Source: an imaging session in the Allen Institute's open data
# When a mouse rests, most inhibitory cells in visual cortex quieten while a few near the surface slowly grow more active

Three times during an hour of a visual task, this mouse stopped running and sat for several minutes. Each time, most of the inhibitory neurons recorded in its primary visual cortex quietened within seconds. But 44 of the 605 cells, most of them close to the brain's surface, did the opposite, and on average did it about ten times more slowly. They hardly noticed a short pause. They climbed for a quarter of a minute or more and then stayed mostly high until the mouse set off again.

Depth sorted the cells in two other ways. Cells near the surface more often became active when the screen was blank, and they lost more of their response when a picture was repeated. Within a third of a millimetre, inhibitory cells differed in what drove them and in how quickly they followed the animal's state.

## The circuit and the experiment

Cortical inhibition comes from several families of neurons. Parvalbumin cells mostly inhibit the cell bodies of excitatory neurons, and somatostatin cells inhibit their dendrites. VIP cells mainly inhibit other inhibitory cells, above all somatostatin cells, which inhibit them in return. Neurogliaform cells, common in layer 1, produce a slow and diffuse inhibition. In this mouse a calcium indicator, jGCaMP8s, was targeted to all inhibitory neurons. The families were therefore recorded together but cannot be told apart, and every cell-type assignment below is a guess.

The cells lay in eight stacked planes, 400 µm wide and 40 to 305 µm deep, each imaged about 9.5 times a second. Cells that seemed to appear in two planes count once. "Upper" means the 242 cells at 40–115 µm, roughly layer 1 and the top of layer 2. "Deep" means the 287 cells at 200–305 µm, lower in layer 2/3. Activity is fluorescence in percent above each cell's own quiet level, and differences are given in percentage points.

The mouse, a male nearly five months old, was head-fixed on a running disc. A natural picture flashed for a quarter of a second every three quarters of a second, with grey between flashes. After several repeats it changed to another of eight pictures, and a prompt lick earned water. On 198 occasions a flash was omitted. Five minutes of grey came before and after the task, and ten repeats of a 30-second film ended the session. By its place in the protocol, this was a later session with the mouse's second set of pictures, so they were no longer new.

The mouse ran for 65% of the task and licked sparingly. It reported 92 of 324 changes (28%), typically after half a second, and licked at under 2% of ordinary repeats.

## 1. At rest most cells quieten, while a slow, superficial minority rises

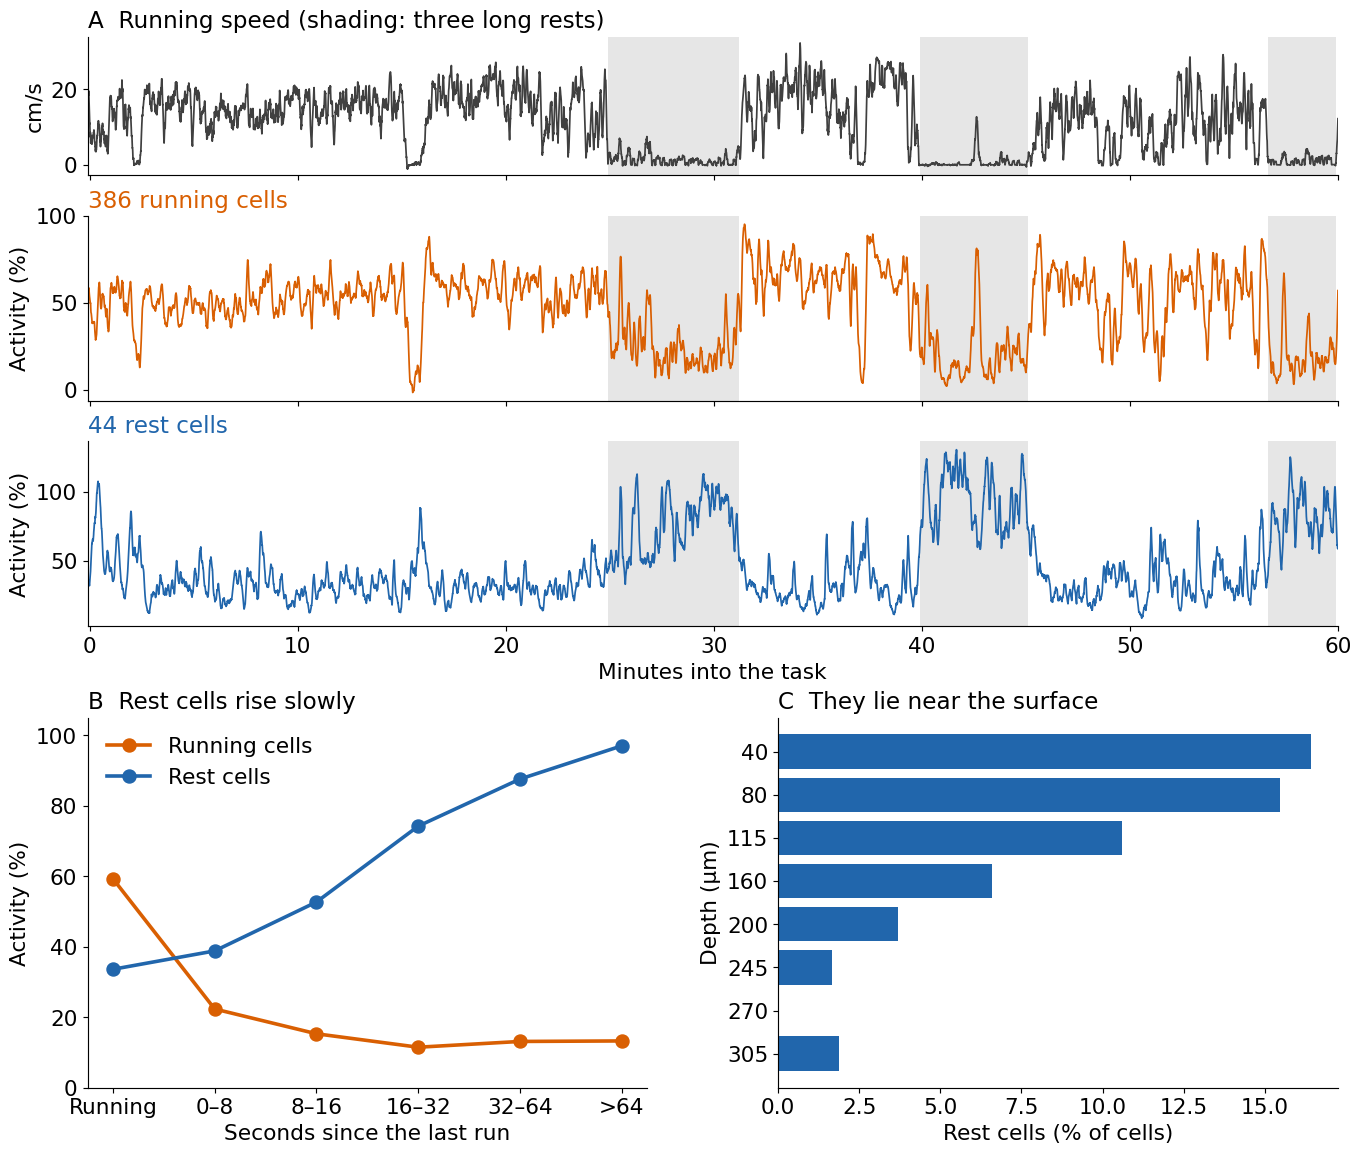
The three long rests lasted about six, five and three minutes, broken by fidgets and one short run. In all three, 386 cells (64%) were clearly less active than during the neighbouring runs. These "running cells" fell on average from 59% to 14% above their quiet level. The 44 "rest cells" (7%) were clearly more active in all three, rising from 34% to 92% (panel A). Each cell kept its preference through the session. Of 63 cells picked out by the first rest alone, 53 rose again in both later rests, against 5% of the other cells.

Rest cells made up 14% of upper cells and under 2% of deep cells (panel C). Even near the surface they were outnumbered, since half of the upper cells were running cells. Their share of the upper cells' summed activity grew from under a tenth to about a third, but that total still fell at rest.

The two groups kept different time (panel B, which pools long and short stops). Within eight seconds of stopping, running cells had completed four fifths of their fall, while rest cells had on average barely moved. Rest cells passed the halfway point roughly 15 seconds after the last run and were highest after more than a minute. The typical running cell best followed the mouse's locomotion averaged over the last 1.4 seconds, or 2 seconds for those near the surface. For the typical rest cell the figure was 15–20 seconds, and it was long in both halves of the session. These cells make a poor clock, though. They took about 26, 6 and 11 seconds to get halfway in the three long rests, and in the last two they neared their full level in about 15 seconds.

The slowness is not a limit of the indicator. A picture change excited 36 of the 44 rest cells, and that response came and went within a second. Movement could also push them down quickly: during two dozen brief fidgets within the rests, they dropped by 14–18 points in about two seconds while running cells rose by about as much.

A shift of the tissue with posture is an unlikely cause. A rest cell typically had a running cell just 32 µm away in the same plane. The rest cell's uncorrected fluorescence rose by 18% at rest while the surrounding mesh of fibres dimmed by 4%. The rise was visible without any background correction in 30 of the 34 upper rest cells. That was true of only one of the five deep ones, which are therefore doubtful. Nor do the cells simply mark giving up on the task. The mouse reported only 2 of 47 changes in the two later rests, but the cells also rose during the first, when it still reported 10 of 35, its usual rate.

Stillness is not their only trigger, however. When the pictures first came on, they surged from 26% to 86% for about half a minute, while the mouse had slowed but was still walking. About ten more times they leapt to a similar level for a few seconds while it was moving, usually together with the running cells. Throughout running, the quick fluctuations of the two groups went together (correlation about 0.4). The strong opposition between them (−0.80) belongs to the scale of half-minutes.

Other work offers candidates. Bugeon and colleagues (Nature, 2022) identified inhibitory cells in visual cortex by their genes. Among those favouring rest were one neurogliaform subtype and a putative layer 1 VIP type, and subtypes favouring rest tended to express more inhibitory acetylcholine receptors. My guess is that the rest cells include such neurogliaform cells, held down during locomotion by a neuromodulator whose effect takes tens of seconds to fade. They could equally be following a slow decline in arousal, which was not measured. Either way, a different mix of inhibitory cells is active in the upper layers of a mouse that has just stopped than a minute later.

## 2. The response to a missing picture looks like a return to the blank-screen state

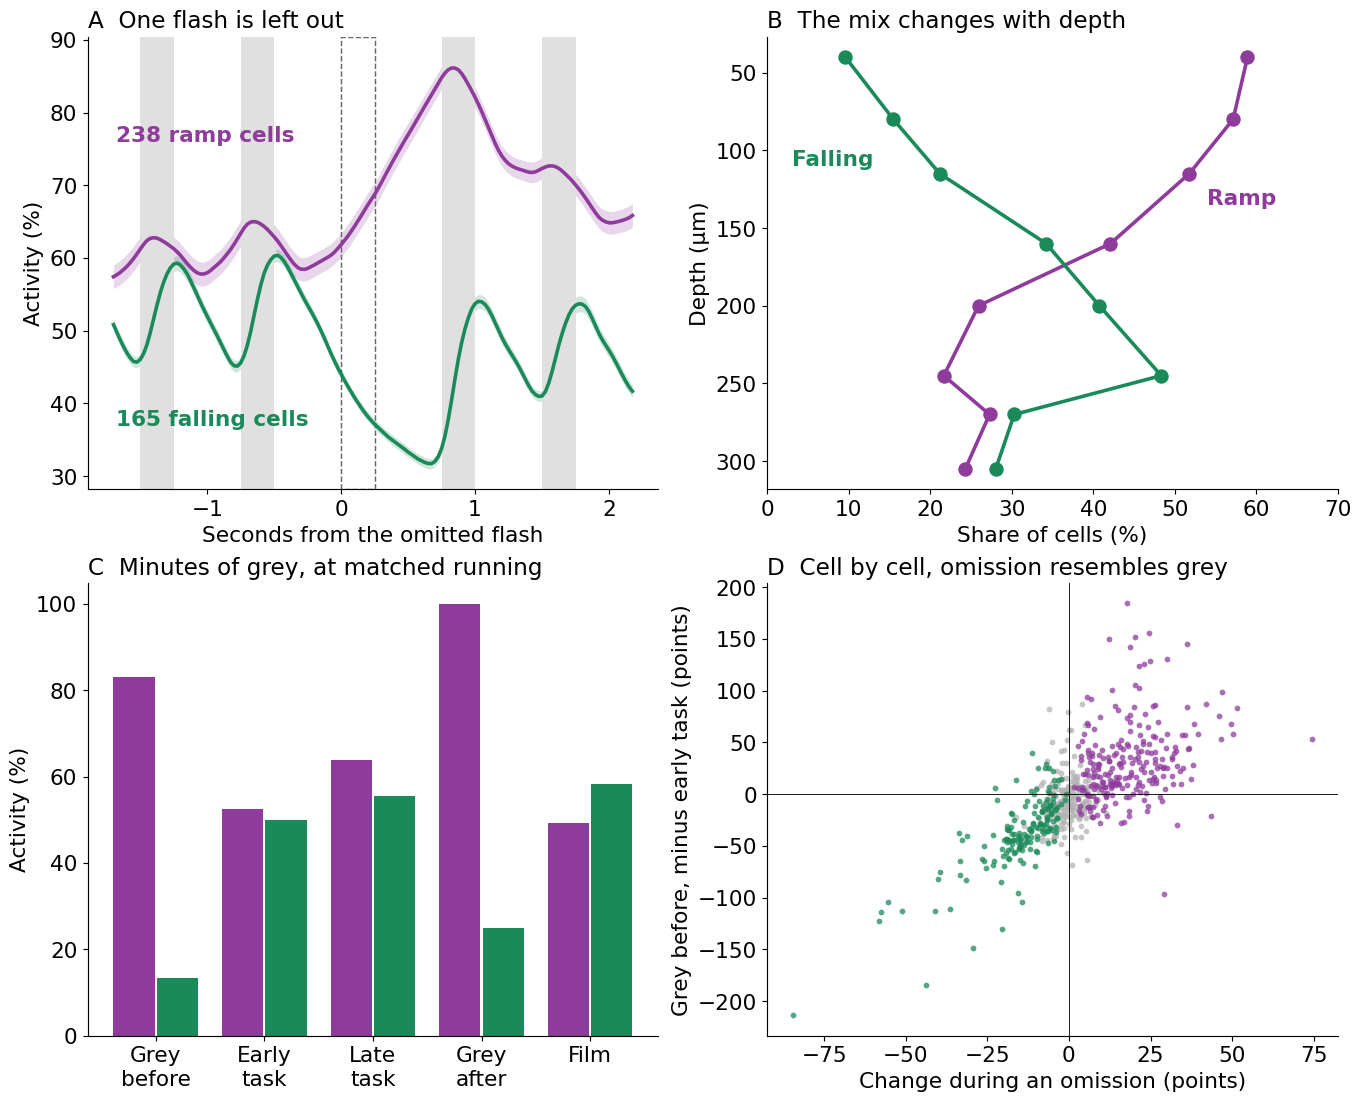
When a flash was omitted, 238 cells (39%) ramped upward through the gap and 165 (27%) fell (panel A, where grey bars mark flashes and the dashed box the omission). Ramp cells made up 56% of upper cells and 25% of deep cells. Falling cells made up 16% and 35% (panel B). The ramp cells were almost wholly separate from the rest cells: only two cells belonged to both groups, whereas 186 ramp cells were running cells.

A rise at a missing stimulus invites the reading that cells are signalling a broken prediction. Three observations favour something simpler.

First, the ramp began about a quarter of a second before the flash was due, as it did in every ordinary gap. An arriving picture normally cut it short. Without one it continued smoothly, from 59% to 86% in the running mouse, with no jump at the moment of omission. It was still climbing when the next picture came.

Second, these cells were about that active before the task had begun, when there was no rhythm to break. At matched running speeds they stood at 83% on the opening grey screen and dropped to 52% early in the task. On the closing grey they reached 100%, and were still at 93% in its fifth minute. The film pushed them back down to 49%. Falling cells did the reverse, sitting at 13–25% on grey and at 50–58% with pictures or film (panel C, same colours).

Third, a cell's average response to one missing flash predicted its behaviour over minutes of grey (panel D). The rank correlation across all cells was 0.74, and it was positive in every plane.

The match is not complete. Among ramp cells alone the correlation was only 0.33, so a preference for grey predicts the direction of the response much better than its steepness. Pictures were not purely suppressive either. A changed picture briefly lifted about a quarter of the ramp cells above their ramp, although the group as a whole rose little more than it did with no picture. Running enlarged the ramp without being needed for it: when the mouse stayed still throughout, it was roughly half as large.

The probable mechanism is release from inhibition, although no connections were measured. On this reading, pictures excite the falling cells, these suppress the ramp cells, and the ramp is the recovery. VIP cells are known to ramp between familiar pictures and through omissions in this task (Garrett and colleagues, eLife, 2020). They also prefer low contrast, with somatostatin cells tuned the opposite way (Millman and colleagues, eLife, 2020). Many ramp cells are thus likely to be VIP cells, and many falling cells somatostatin or parvalbumin cells. A study of passively viewing mice likewise concluded that such ramps reflect relaxation from the last stimulus (Huang and colleagues, Science Advances, 2026). The fixed rhythm used here cannot exclude an added contribution from expectation.

## 3. Upper cells lose more of their response when a picture repeats

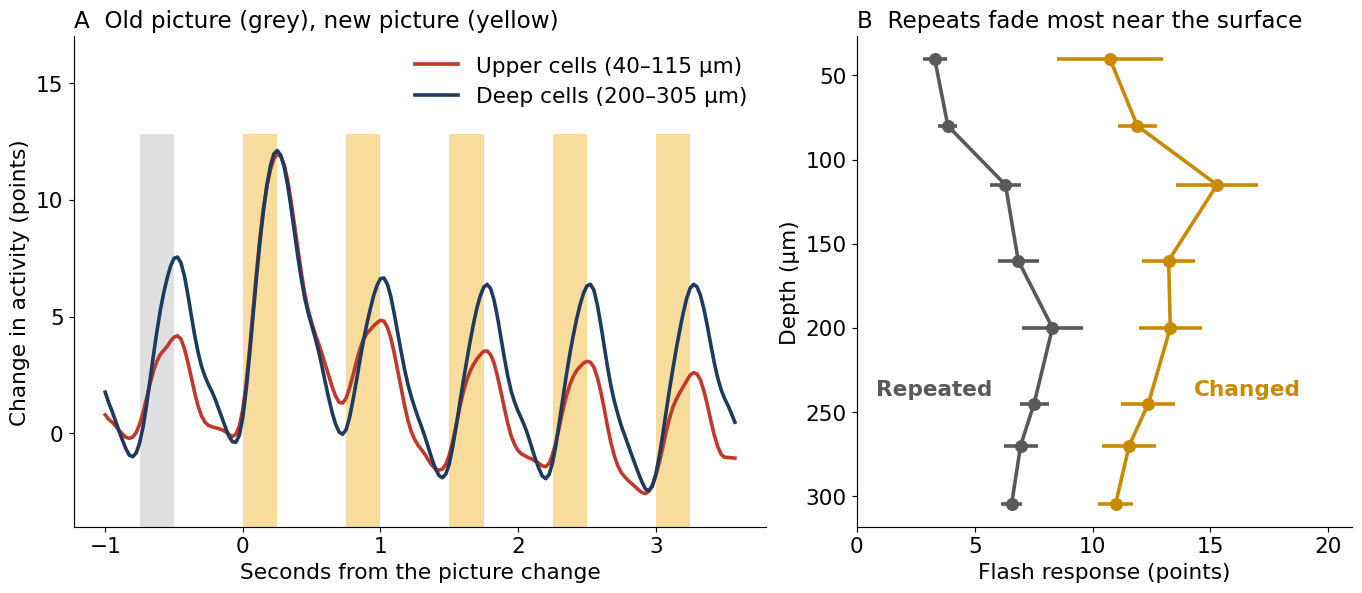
Among the 433 cells whose activity rose at one or more pictures, upper and deep cells responded about equally to a change, by 12.5 and 11.8 points. They parted when the picture repeated. From its fifth showing onward, upper cells kept 35% of their response and deep cells kept 61% (panel B). Adaptation was essentially complete by the fourth flash, a little over two seconds after the change. Panel A shows changes that drew no lick, so reward plays no part in it.

About a fifth of these cells were ramp cells that rose no more with a picture than without one, but they do not explain the gradient. Among falling cells alone, upper cells kept 34% and deep cells 65%. The gradient was also present in uncorrected fluorescence.

Running mattered as much as depth. Upper and deep cells kept about 40% and 70% of their response in the running mouse, but only about 10% and 25% in the still one. Running added four or five points to both kinds of response, which mattered much more for the small one. Responses to repeats grew from about 2 to 7.6 points and responses to changes from 9.3 to 13.4. In proportion, a change stood out more in the still mouse.

Across the population, 358 cells responded reliably more to changes than to repeats, and 35 appeared to prefer repeats. That second group is probably an illusion. Most were running cells, and the mouse tended to brake at a change. When it was already still, their preference vanished.

A likely mechanism is short-term depression in the excitatory pathways that carry each picture, so that a different picture arrives through fresher synapses. I would guess that upper cells draw on input that has passed through more adapting stages, while deep cells receive more direct drive from layer 4. Different cell types at different depths could produce the same gradient.

## 4. The previous picture shapes both the response and the mouse's report

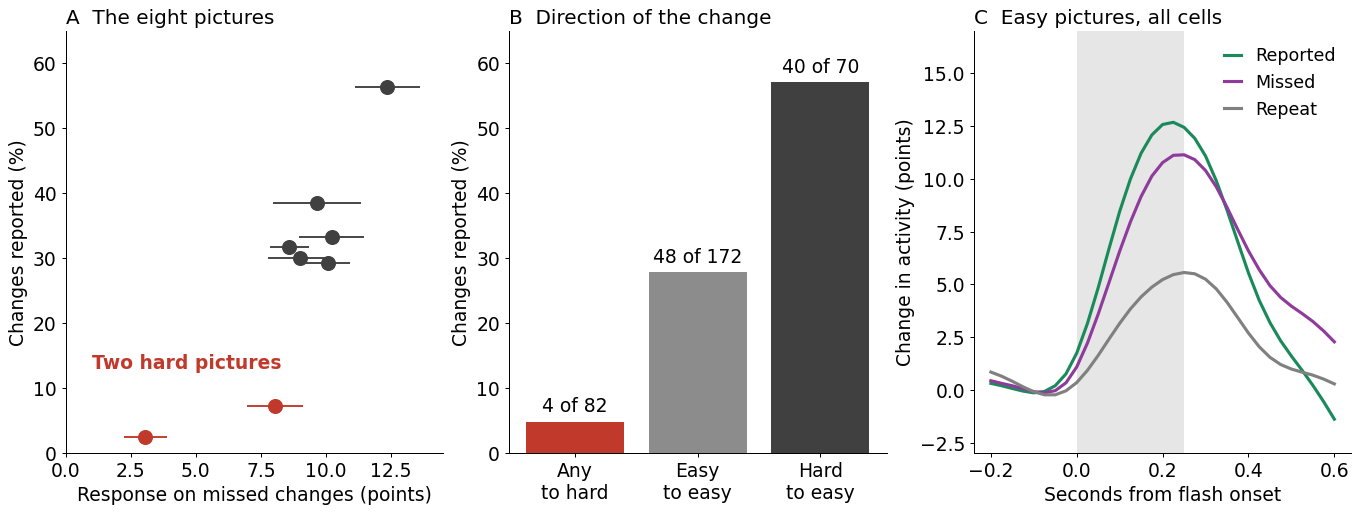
The eight pictures were far from equal. The mouse reported only 4 of 82 changes to two "hard" pictures, against 88 of 242 changes to the six "easy" ones. The average response of all inhibitory cells to a picture tracked how often it was reported (correlation 0.87 across eight pictures, panel A). This held for responses measured only on missed changes, so licking did not cause it. The two hard pictures also suppressed the ramp cells least, leaving them at 69–70% against 51–62% for the others. For those cells, the hard pictures were the most like a blank screen.

A picture that was hard to notice arriving was easy to notice leaving (panel B). An easy picture was reported 57% of the time when it replaced a hard one, and 28% of the time when it replaced another easy one. The inhibitory response showed the same order, at 12.0 against 9.8 points, and the difference remained on missed changes. Whether the previous change had been rewarded had no detectable effect on the response.

This is what a circuit would do if its memory of the last picture were simply the adaptation that picture left behind. A weak picture would depress few synapses, so its successor would arrive at nearly full strength. Hu and colleagues (PLoS Computational Biology, 2021) found that a model with depressing synapses partly reproduces such lopsided choices in this task. In keeping with it, the mouse here licked at 9% of unchanged pictures that followed an omission, about five times its usual error rate, as though the longer gap had partly refreshed the picture.

Response size cannot be the whole rule. One hard picture evoked 8.0 points and was reported 7% of the time, while an easy one evoked 8.6 points and was reported 32% of the time.

## 5. Missed changes still reach the inhibitory circuit

On average the cells responded almost as strongly to missed changes as to reported ones (panel C of the last figure). With picture, preceding picture, running and time in the session taken into account, the difference was 0.3 points, with a standard error of 0.8. About one cell in ten did differ, in either direction, but braking accounted for most of this. The pattern across cells identified the new picture on 92% of missed changes and 93% of reported ones, in trials the readout had not been trained on, where chance is 12.5%. Even the hard pictures were identified 89% of the time.

The mouse often braked when no lick was recorded. When it was running fast and missed a change to an easy picture, it still halved its speed within half a second on 43 of 71 occasions (61%). It did so for 17% of ordinary repeats and 14% of missed hard pictures. Many misses of easy pictures were therefore probably seen, with the choice to lick made beyond this circuit. Some may have been licks that failed to register, since even rewarded changes usually yielded only one or two.

## 6. The circuit changed little over the hour, although behaviour did

The mouse reported 42% of changes in the first twenty minutes and 11% in the last twenty, and the decline was as steep when it was running. Over the same span, at matched speeds, responses to repeats, responses to changes and the omission ramp each shrank by 15% or less. The last two declines were within trial-to-trial noise. The focal planes also drifted by 4–8 µm, so even this small loss may not be biological.

A readout built on the first twenty minutes still identified up to 80% of the changed pictures in the last twenty, and nearly two hundred omissions did little to wear down the ramp. The fall in licking more plausibly reflects waning motivation than a fading visual signal.

## 7. Almost no inhibitory cell ignored the screen

Repeated flashes measurably raised or lowered activity in 489 cells (81%). The remaining 116 might have passed for non-visual, but 78 of them were ramp cells, which revealed themselves when a picture was withheld. The film drove a repeatable pattern in 90% of all cells. Only nine cells (1.5%) responded to none of the flashes, changes, omissions or film. Most of these were dim, and six still varied with running. Discounting weak responses that could come from surrounding fibres raises the share to about 4%, and cells that were entirely silent may have escaped detection.

Responding to the screen did not mean being ruled by it. From one flash to the next, recent running predicted 22% of the typical cell's variation in activity, and the sequence of pictures about 4%. Removing the pictures altogether mattered more: minutes of grey shifted the typical cell by 23 points, against 30 for the switch between running and rest. This fits the known wiring of inhibitory cells, which pool input from many excitatory neighbours and also receive signals about the animal's state. In this one mouse, the pictures reached nearly every inhibitory cell. But as long as they kept flashing, which cells were most active depended less on the picture than on whether the animal was running, and on how long ago it had stopped.

